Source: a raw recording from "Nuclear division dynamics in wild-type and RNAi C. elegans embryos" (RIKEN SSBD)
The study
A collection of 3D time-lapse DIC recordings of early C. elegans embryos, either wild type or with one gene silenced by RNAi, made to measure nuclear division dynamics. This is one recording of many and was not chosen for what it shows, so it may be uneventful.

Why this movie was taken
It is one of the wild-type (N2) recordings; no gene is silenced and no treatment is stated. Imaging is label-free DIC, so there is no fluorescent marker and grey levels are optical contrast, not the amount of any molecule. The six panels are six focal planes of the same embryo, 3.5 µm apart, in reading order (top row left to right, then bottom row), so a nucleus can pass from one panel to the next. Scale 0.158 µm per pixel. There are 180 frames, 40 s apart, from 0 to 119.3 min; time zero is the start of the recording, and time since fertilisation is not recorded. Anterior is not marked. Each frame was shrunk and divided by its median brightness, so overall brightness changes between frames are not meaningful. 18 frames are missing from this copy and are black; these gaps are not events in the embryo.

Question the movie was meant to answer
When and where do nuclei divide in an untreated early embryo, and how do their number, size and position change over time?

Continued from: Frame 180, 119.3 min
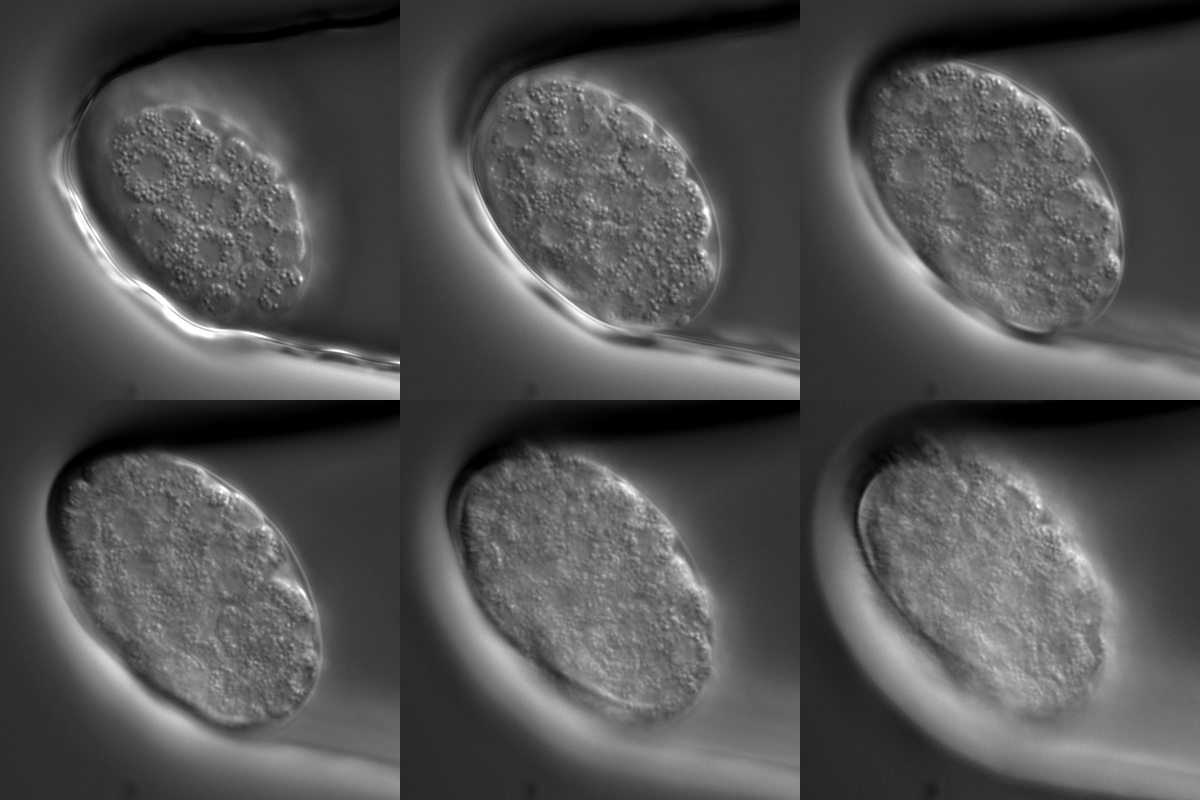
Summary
The embryo cleaves without growing, and each lineage runs its own nuclear cycle. Paired pronuclei off-centre at 0.0 min had centred by 2.7 min and lost their outlines by 5.3 min. By 8.0 min the zygote had split into larger AB and smaller P1, consistent with PAR-dependent spindle displacement known from other work. AB's spindle swung from the depth of the cell into the focal plane at 18–19 min; AB had divided by 20.7 min and P1 by 22.7 min. AB daughters, EMS and P2 followed in order between about 34 and 41 min, giving a probable eight cells. MS, E and C then divided in turn at about 55, 56 and 59 min.

Later AB cleavages came near 48–50, 65–66 and 89–90 min, and another probably at 116–118 min. Presumed MS daughters divided at 75–77 min and granddaughters at 99–100 min. Repeatedly, nuclei lost their outlines, cells cleaved, nuclei reformed and enlarged, and cells flattened together. At 61.3 min there were roughly fifteen cells; by 92.0 min, probably the low or mid forties. The two probable E daughters kept their nuclei from about 57 to 95 min while those nuclei moved about 6 µm inward from the ventral flank, which fits the start of gastrulation.

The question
The movie answers it partly: clearly to about fifteen cells, then progressively less so. The 0.0–22.7 min frames show when and where the first divisions occur, and 34.0–43.3 min shows the next order. The 61.3 min frame shows many nuclei spread through several planes, generally smaller than at four cells. AB rounds lengthen from about 13–15 to 17–18, then about 25 and perhaps 27 min, read from nuclear disappearance and new boundaries. After about 60 min, counts and most identities are estimates. After 94 min, the fluid edge, depth shifts and missing frames make nuclear loss in deep planes unreliable evidence of mitosis.

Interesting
1. AB cycles lengthen, and neighbouring AB cells are not exactly synchronous (43.3–51.3 min). Falling cell volume or changing cell-cycle regulators could slow them. I am confident of the trend, though the last interval is tentative. Histone and membrane reporters with lineage tracing could compare period with cell size; altering embryo size would test causality.

2. Two nuclei followed from E's division stayed intact through two AB rounds and moved inward, most clearly at 66–94 min. They are probably Ea and Ep ingressing, with a cycle of about 40 min. Confidence is moderate: closure of the surface and their fate after 96.6 min are not visible, and nuclei can move within cells. An *end-1* or *end-3* reporter, with tracked membranes and non-muscle myosin, would test this.

3. Flank cells became lobed by 117.3–119.3 min, with the fluid edge wrapped around the egg. Mitotic rounding is likely, since nuclei faded just before, but drying, osmotic stress or focus drift could contribute. Confidence in the cause is low. Repeating in a sealed, hydrated mount with a membrane marker would separate these.

